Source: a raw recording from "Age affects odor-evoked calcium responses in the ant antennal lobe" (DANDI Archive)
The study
The authors image odour-evoked calcium signals in the antennal lobe of living clonal raider ants (Ooceraea biroi), asking whether odour coding differs between young, nurse-like ants (about two weeks old) and older, forager-like ants (about two months old). Ants received five general odorants, two alarm pheromones or paraffin oil solvent; odours were at 3% or 48%.

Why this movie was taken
It is one recording of that collection, not chosen for what it shows. A 60-day-old worker (clonal line B; ie1-DsRed, ObirOrco-QF2, 15xQUAS-GCaMP6s) is given 48% ethylpyrazine, a general odorant, triggered from 2.4 to 7.4 s. GCaMP6s reports calcium in Orco-positive olfactory sensory axons in the glomeruli. Right antennal lobe; up is lateral, right is anterior, but the picture may be rotated or mirrored. Top row: mean of 4 planes 25-70 µm deep; bottom row: 4 planes 85-130 µm deep. Left: fluorescence. Right: dF/F against the first 3 volumes (dark grey none, brighter a rise, black a fall). Two-photon, 40 volumes 1.21 s apart, 0 to 47.18 s; 0.385 µm per pixel. Only 8 of 33 planes are used, so some glomeruli are missed. Planes are aligned in x and y only: depth shifts can cause flicker or lobe-wide mottling, and bleaching can cause slow dimming.

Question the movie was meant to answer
Does calcium in the antennal lobe of an older ant change around the ethylpyrazine stimulus and, if so, where, when and for how long?

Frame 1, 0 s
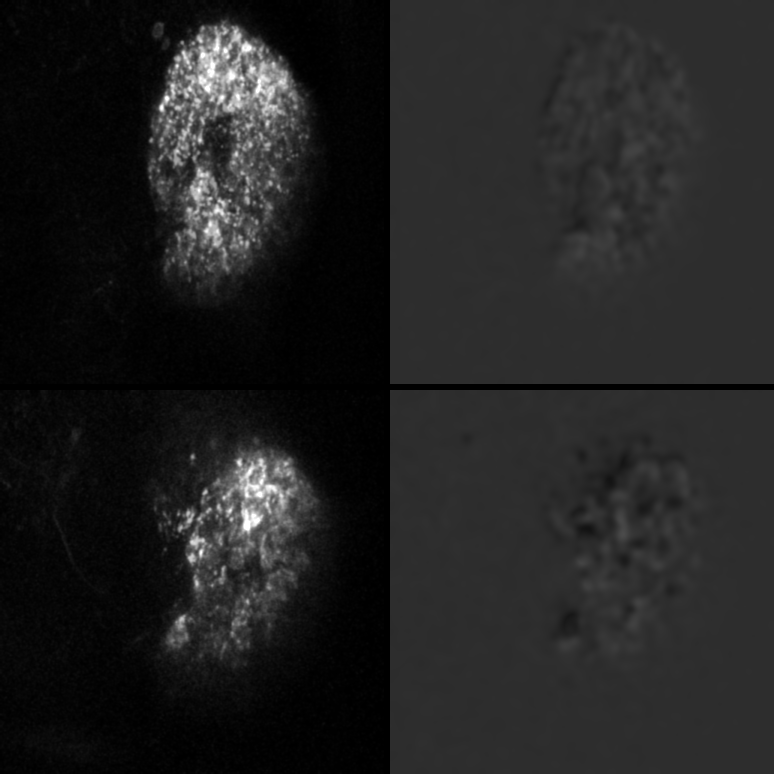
The antennal lobe is at rest, about 2.4 s before ethylpyrazine, and its olfactory sensory axons show no organised calcium response. These axons come from antennal neurons in which Orco forms odour-gated channels with tuning receptors. In insects generally, neurons sharing a receptor converge on the same glomerulus, so an odour's identity appears as a spatial pattern of active glomeruli. Spikes reaching the terminals open calcium channels, and GCaMP6s should brighten there; its slow kinetics outlast brief firing. Local interneurons and projection neurons, which process this input and carry it onward, are unlabelled.

Resting GCaMP6s fluorescence outlines a densely innervated superficial lobe around a dim pocket, probably neuropil or tracts with few Orco-positive axons. Deeper down, the terminals form coarser, patchier clumps, including a small cluster set apart at the lobe's edge. This brightness reflects reporter amount and axon density as well as resting calcium, so bright patches need not be active.

The dF/F is near zero, with fine mixed rises and falls, stronger in the deep planes. Because this volume belongs to its own baseline, that mottling more likely reflects noise or small depth shifts than signalling. The test is whether the older ant's lobe then activates a few glomeruli, many or none.

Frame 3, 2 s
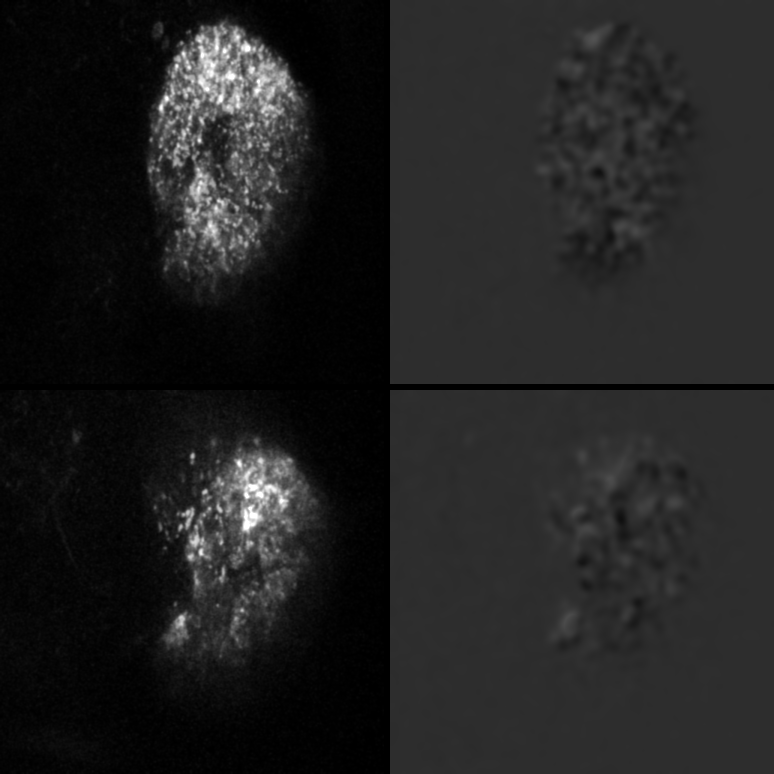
The sensory axons still show no organised calcium response as the odour is triggered. This volume starts almost at trigger onset, so ethylpyrazine has probably had little time to reach the antenna, open receptor-Orco channels and drive spikes to the terminals. No glomerulus-sized group of terminals brightens consistently; fine rises and falls remain mixed across both depths.

The small cluster apart from the deep lobe goes from below baseline to slightly above it, while one end of the superficial lobe does the reverse. Such reversals are partly built in, because these three volumes define the baseline and their deviations must roughly cancel. The deep terminals also change in texture, and a thin fibre outside the lobe fades, so a slight depth shift probably brings different axons into the planes. This strengthens the earlier reading of the mottling. It also sets the flicker that a real odour response must exceed, in a compact territory and over several volumes.

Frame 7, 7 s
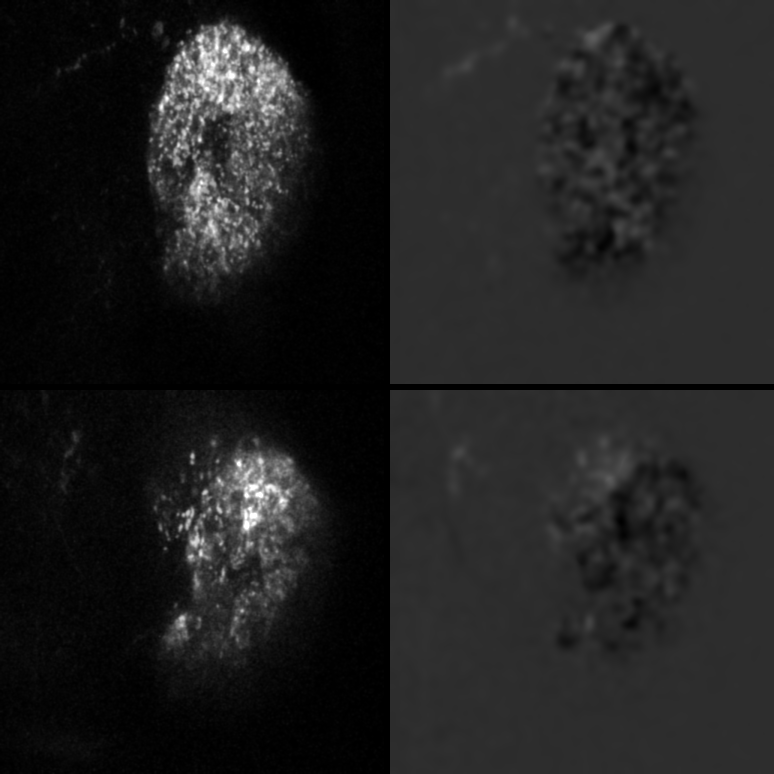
The sensory axons have now had almost the full five seconds of ethylpyrazine, yet no glomerulus-sized group of terminals shows a clear calcium rise. The most visible candidate is a weak patch at the nominally lateral edge of the deep lobe, but it was already above baseline when the odour was triggered at 2.4 s, too early for odour-driven spikes, and has grown little since. It borders an equally persistent fall, a pairing that suggests displaced axons more than firing. The small separate cluster rises and then falls partly below baseline, so it shows no sustained activation.

Falls deepen across both depths by 7 s. Odour-driven suppression of spontaneous firing could lower terminal calcium, but here a depth shift, perhaps with bleaching, is likelier: thin fibres outside the lobe appear at both depths, while a neighbouring deep stretch fades.

Another recording of this ant with the same odour shows that its axons can respond, because a compact group near the nominally anterior edge of the deep lobe brightens strongly from about 7 s. Here the matching axons are still within about 5% of baseline, so any response is later, weaker or absent.

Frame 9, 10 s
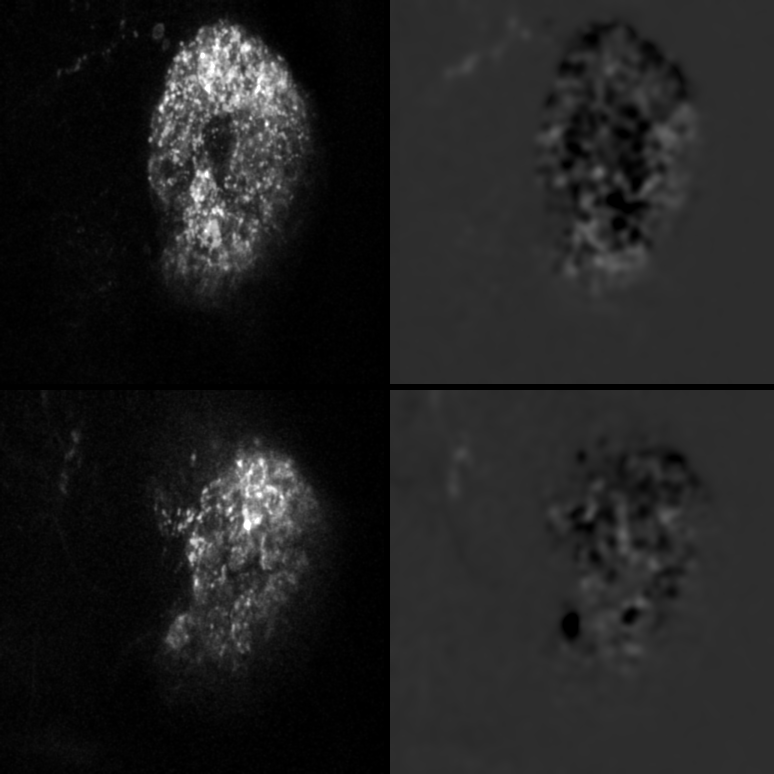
The sensory axons show no convincing odour response about two seconds after ethylpyrazine ends; the abrupt changes here are more likely the brain shifting in depth. The deep axons move first, at about 8 s: the lobe's deep signal drops by several per cent, its texture changes, and the lateral patch I flagged as a candidate loses its rise. The superficial axons hardly change until the next volume. If each volume is scanned from the surface down, the movement may have begun partway through the earlier one.

By 10 s, the superficial lobe's core falls while parts of its rim and one end rise. The axon-poor pocket widens and the terminals look coarser. Slightly deeper planes through a dome would expose more rim and core in this way, and muscle or haemolymph movement could push the brain this fast.

The small separate deep cluster is less easily dismissed, since it falls from 7 s to 10 s. Suppressed firing in one glomerulus is possible, but its texture changes too, so displacement remains likelier. A small spot near the deep lobe's anterior edge now brightens, in the place where this ant's axons answered the same odour in another recording. It appears during the shift, so it could be either calcium or displaced terminals.

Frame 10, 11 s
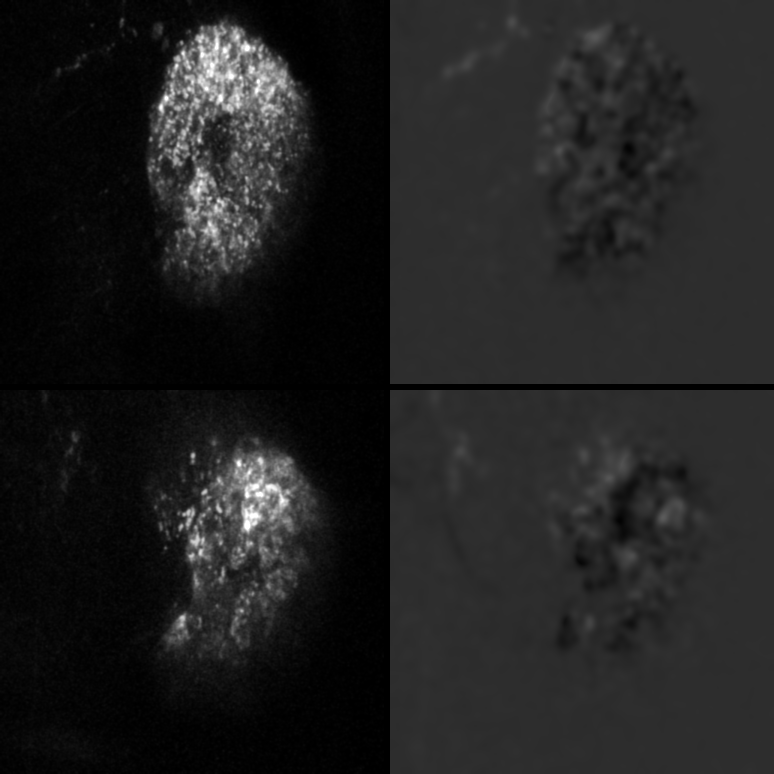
The brain has mostly sprung back toward its earlier depth, and one small group of deep sensory axons now probably shows a weak, late calcium response to ethylpyrazine. A compact patch near the nominally anterior edge of the deep lobe, about 7 µm across, is roughly 20% above baseline about 3.5 s after the odour ends. Elsewhere the deep axons have regained almost the texture they had during the odour, so a depth change should not lift one spot alone, and this is the strongest local rise in the deep lobe. In another recording of this ant with the same odour, an overlapping group of axons responded much more strongly, which makes chance displacement less likely. The delay is unexplained.

The superficial core's deep fall largely lifts within one volume, while the end that had risen drops below baseline. Calcium clearance and slow GCaMP6s would not readily reverse rises and falls together this quickly, so this supports the depth-shift reading of 10 s. The return is incomplete, since thin fibres outside the lobe stay above baseline.

The separate deep cluster loses part of its fall, and the lateral deep edge rises again as it had before the shift. Both fit displaced terminals returning.

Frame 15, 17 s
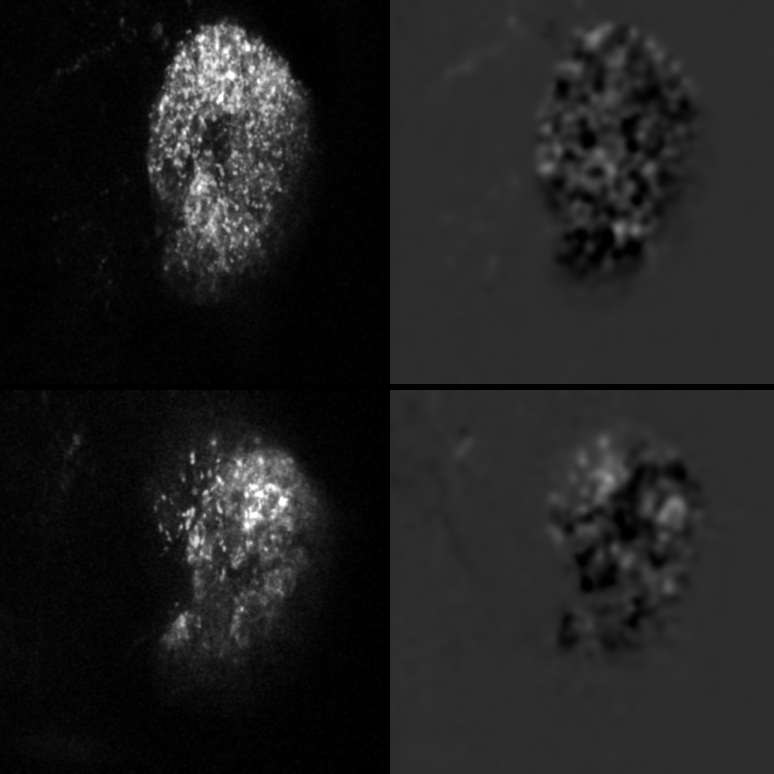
The probable odour response in the deep anterior axons has strengthened 4 to 10 seconds after ethylpyrazine ends, while the brain drifts slowly around it. The patch is now about 39% above baseline, whereas the deep lobe as a whole and the ring of axons around the patch are slightly below it. Continued growth after the odour is slow for sensory neurons, but in another recording of this ant the overlapping axons also kept brightening for several seconds after offset, and in Drosophila calcium in olfactory receptor axons can stay changed after an odour ends (PMC5960692). Drift could still add to it.

Elsewhere, interleaved rises and falls strengthen volume by volume across both depths. Bleaching alone would not produce the rises, and the speckled rise at the deep lateral edge has no counterpart in this ant's other recording with the odour, so these look like displaced terminals.

The superficial lobe's nominally medial end dims steadily from 12 s. Suppressed firing is possible, but the axons beside it brighten, so this end is more likely tilting out of the planes. Fibres outside the lobe fade back toward baseline meanwhile, so the 11 s return did not settle: the lobe is now probably tilting or deforming rather than repeating the 10 s shift.

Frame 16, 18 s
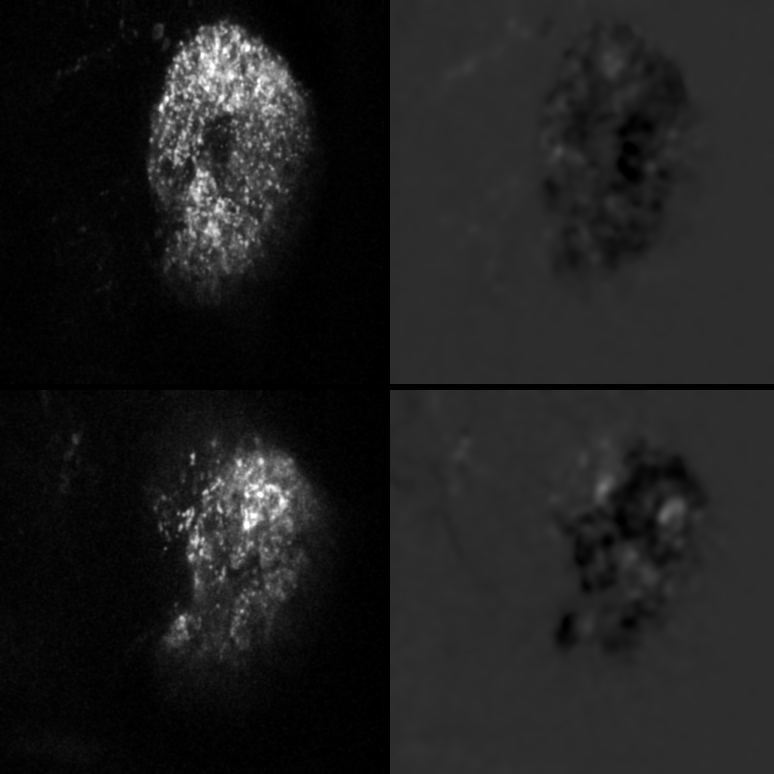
The superficial lobe has probably moved abruptly again, while the deep anterior axons keep most of their probable odour response nearly 11 seconds after ethylpyrazine ends. The intense speckle of rises and falls across the superficial axons mostly collapses within one volume, and the medial end regains more than half its lost signal. Axons spread across the lobe would hardly reverse opposite calcium changes together so fast, so the medial dimming was largely displacement. My slow-drift reading was therefore incomplete: part of the shift snaps back.

The return is not to the starting depth. The axon-poor pocket is wider and terminals beside it stay below baseline, a mild echo of 10 s. The remaining slight dimming may include bleaching.

Deep down, the lateral speckle shrinks to a small spot, as displaced terminals would. The compact anterior patch instead stays about 29% above baseline although the deep lobe as a whole drops by about 9%. A rise that survives a shift erasing its neighbours' changes is better explained by calcium than by position, though the falls around it and at the separate cluster's outer edge survive too.

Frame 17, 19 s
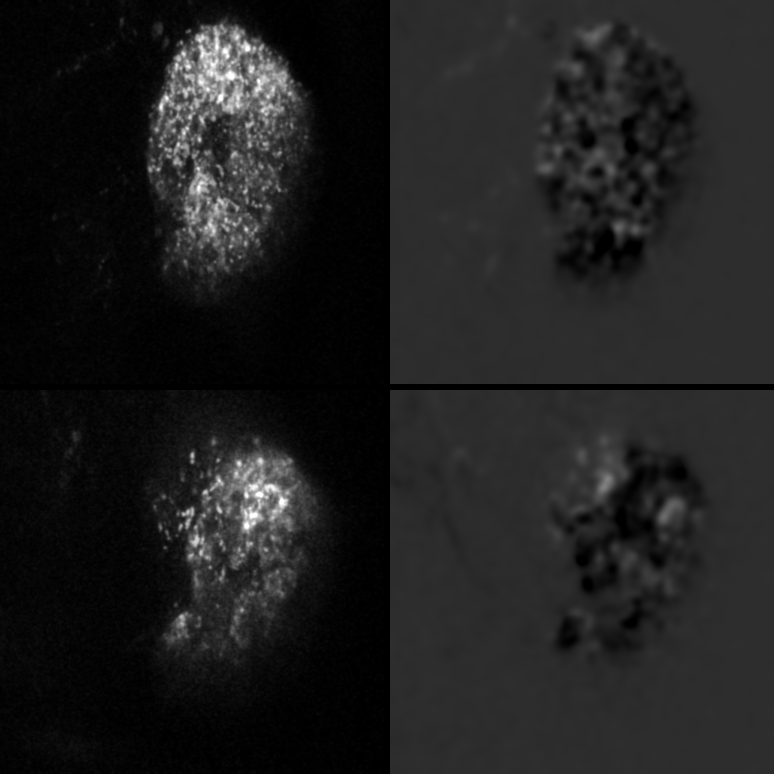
The superficial lobe has probably slipped back to the displaced position it held before 18 s, while the deep anterior axons hold their probable odour response about 12 seconds after ethylpyrazine ends. Within one volume, fine interleaved rises and falls return across the lobe and the medial end drops well below baseline again, while a few terminals just beside it brighten. The broad fall next to the axon-poor pocket breaks into smaller spots, as if the planes have moved off it. Axons serving many glomeruli would be unlikely to drop, restore and drop again in this same arrangement, so recurrent movement, perhaps from muscle or haemolymph, explains it better than suppressed firing.

The deep terminals change less, although the lateral speckle partly returns, as expected of displaced axons. The compact anterior patch is nearly unchanged through both steps of this excursion, at about 32% above baseline. Indifference to movement fits slow or sustained calcium, although its surroundings also hold their falls.

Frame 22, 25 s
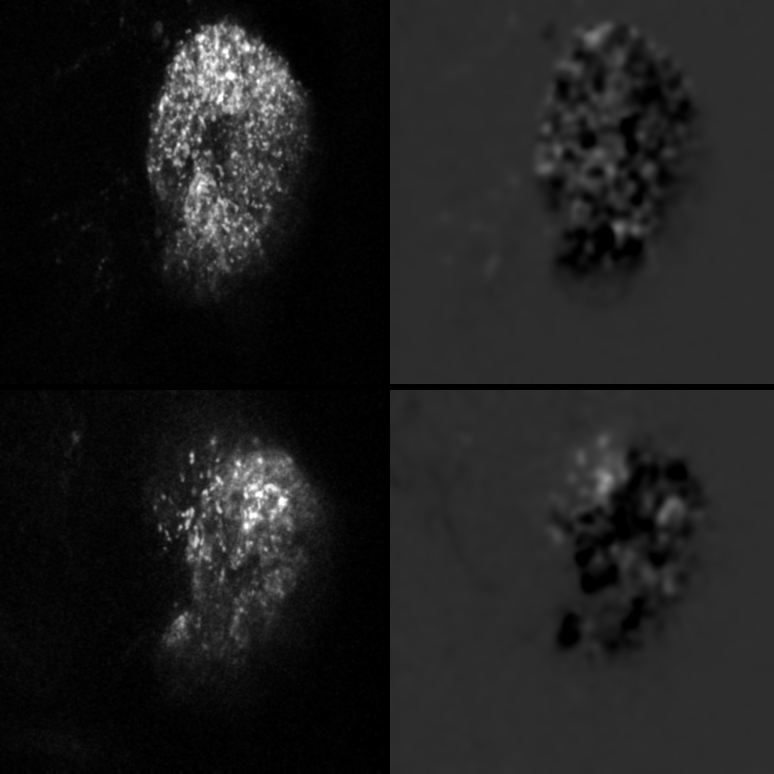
The deep anterior axons still carry their probable odour response up to nearly 18 seconds after ethylpyrazine ends, while the rest of the lobe sits in its displaced position with slow creep in the deep part. Superficially, the same interleaved rises and falls persist with only modest strengthening, and the medial end stays dim, so the snap-back at 18 s does not recur. A thin fibre outside the lobe fades toward baseline, consistent with small continued movement.

In the deep terminals, falls along the nominally posterior side spread and deepen, mainly by 22 to 23 s, while the lateral speckle strengthens beside them and a faint rise appears at the posterior edge. The separate cluster's fall also strengthens. Late suppression cannot be excluded, but paired gains and losses fit displaced axons better, with bleaching perhaps adding to the losses.

The compact anterior patch holds near 38% above baseline to 24 s and is about 29% above at 25 s, while the deep lobe as a whole sinks to about 11% below. GCaMP6s should fade over seconds once calcium clears, so calcium entry is probably sustained, perhaps because odour lingers or the neurons keep firing. This ant can do this: in another recording with the same odour, the overlapping axons stay bright for about 40 seconds.

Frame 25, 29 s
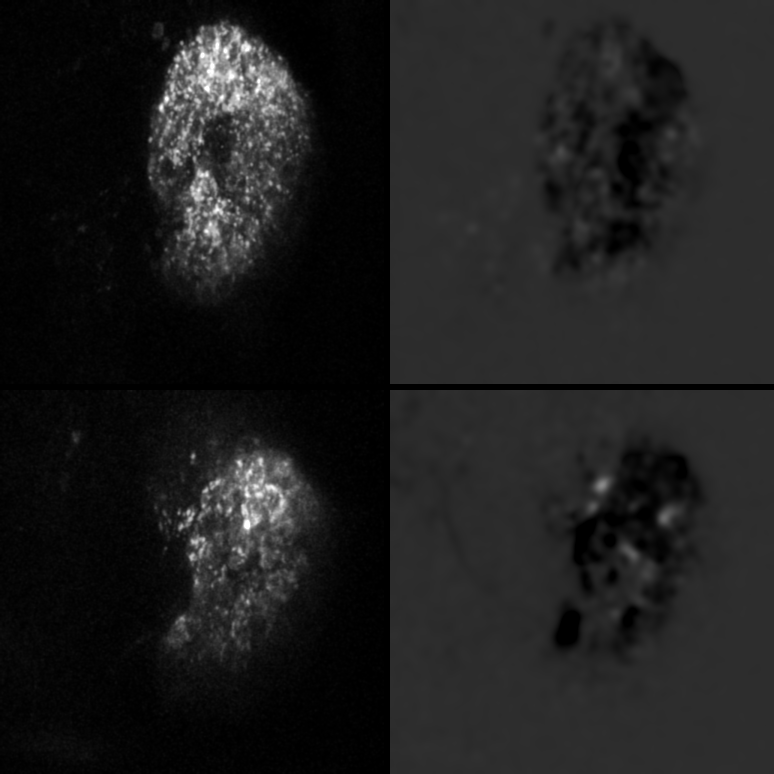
The lobe has probably jumped again, and through the jump the centre of the deep anterior response stays bright nearly 22 seconds after ethylpyrazine ends. The axons barely change through 28 s. Within the next volume, the superficial speckle largely collapses, the medial end regains most of its signal and the axon-poor pocket widens. This closely repeats 18 s, so the lobe probably flips between two positions, perhaps driven by intermittent muscle contraction or haemolymph pumping.

The deep axons move too, with clumpier terminals coming into view and the lateral speckle shrinking to one small spot. The compact anterior patch becomes smaller as its outline changes, but its core remains more than 40% above baseline while the deep lobe averages about 17% below. Movement therefore changes how much of this group is in view without abolishing its rise, which fits sustained calcium better than displaced terminals alone.

The separate cluster's fall also survives and is deeper here. Suppressed firing is possible, but displacement or bleaching remains likelier. Remaining superficial falls beside the pocket and along the lateral-anterior rim probably reflect incomplete return, perhaps with bleaching.

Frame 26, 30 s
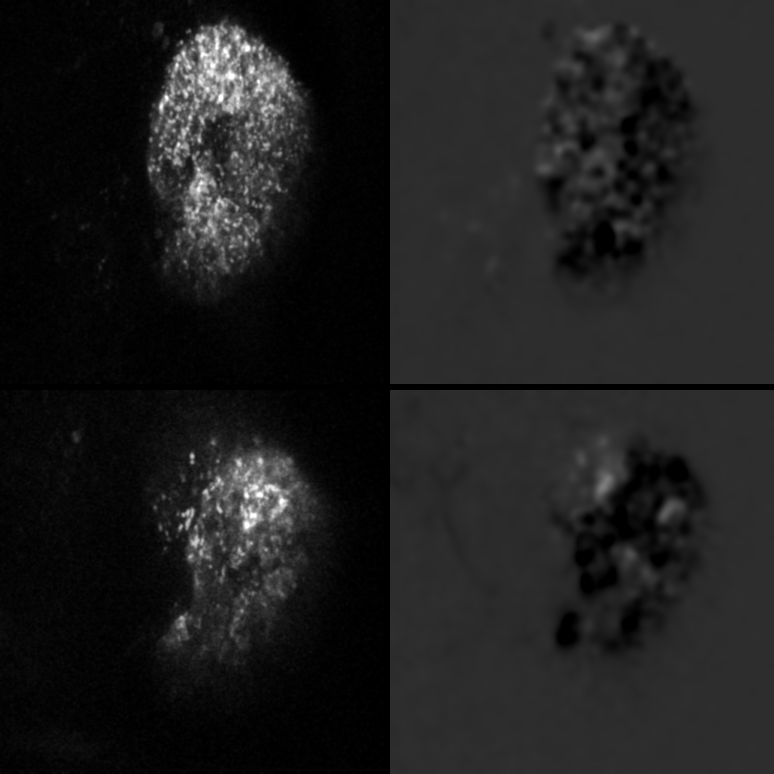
The lobe has probably sprung back from its 29 s jump, and the deep anterior axons remain about 24% above baseline nearly 23 seconds after ethylpyrazine ends. Within one volume, interleaved rises and falls return across the superficial lobe, the broad fall beside the axon-poor pocket breaks into small spots, and the medial end dims again. This repeats the step from 18 to 19 s, so my picture of two alternating positions needs refining: the lobe more likely makes brief excursions, one or two volumes long, from a slowly creeping position. Muscle contraction or haemolymph pumping could drive them.

The deep axons move as well. The lateral spot spreads back into a cluster of rises as scattered terminals at that edge come into view, while neighbouring axons lose signal. The compact anterior patch regains its breadth but its core is less bright than before the jump, perhaps because calcium has begun to clear or creep has moved it. The separate cluster's fall does not track the stimulus, and lasting displacement remains likelier there than suppressed firing.

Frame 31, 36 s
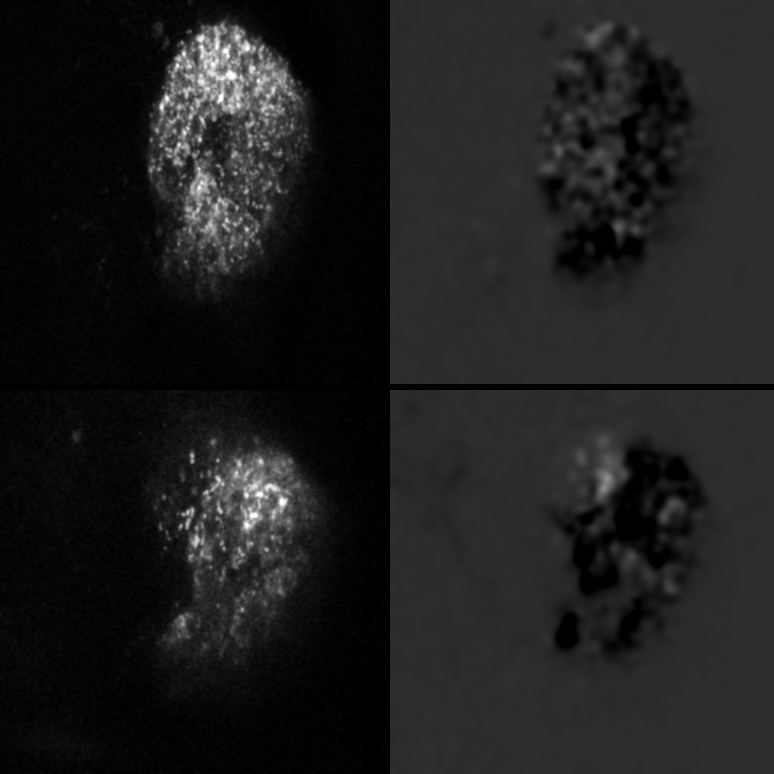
The lobe has probably resumed its slow creep without another jump, and the probable odour response of the deep anterior axons is weakening but present nearly 29 seconds after ethylpyrazine ends. Superficially, the medial end loses a little further signal, mostly by 31 s, while a few terminals beside it stay above baseline. The interleaved pattern elsewhere barely changes, and thin fibres outside the lobe stay faint, as if they have left the planes.

In the deep lobe, falls spread and merge through the core from about 34 s, while the lateral cluster of rises persists and a faint rise emerges near the anterior-medial edge. Late suppression of firing cannot be excluded, but losses this gradual, set beside gains, fit continuing displacement with some bleaching better.

The compact anterior patch is now about 18% above baseline, half its earlier peak, about 25 seconds after it appeared. Part of that loss is shared with the whole deep lobe, which averages about 17% below baseline. Relative to its surroundings the patch has hardly decayed, so calcium there is probably still raised, although displacement of neighbouring axons makes the true level uncertain.

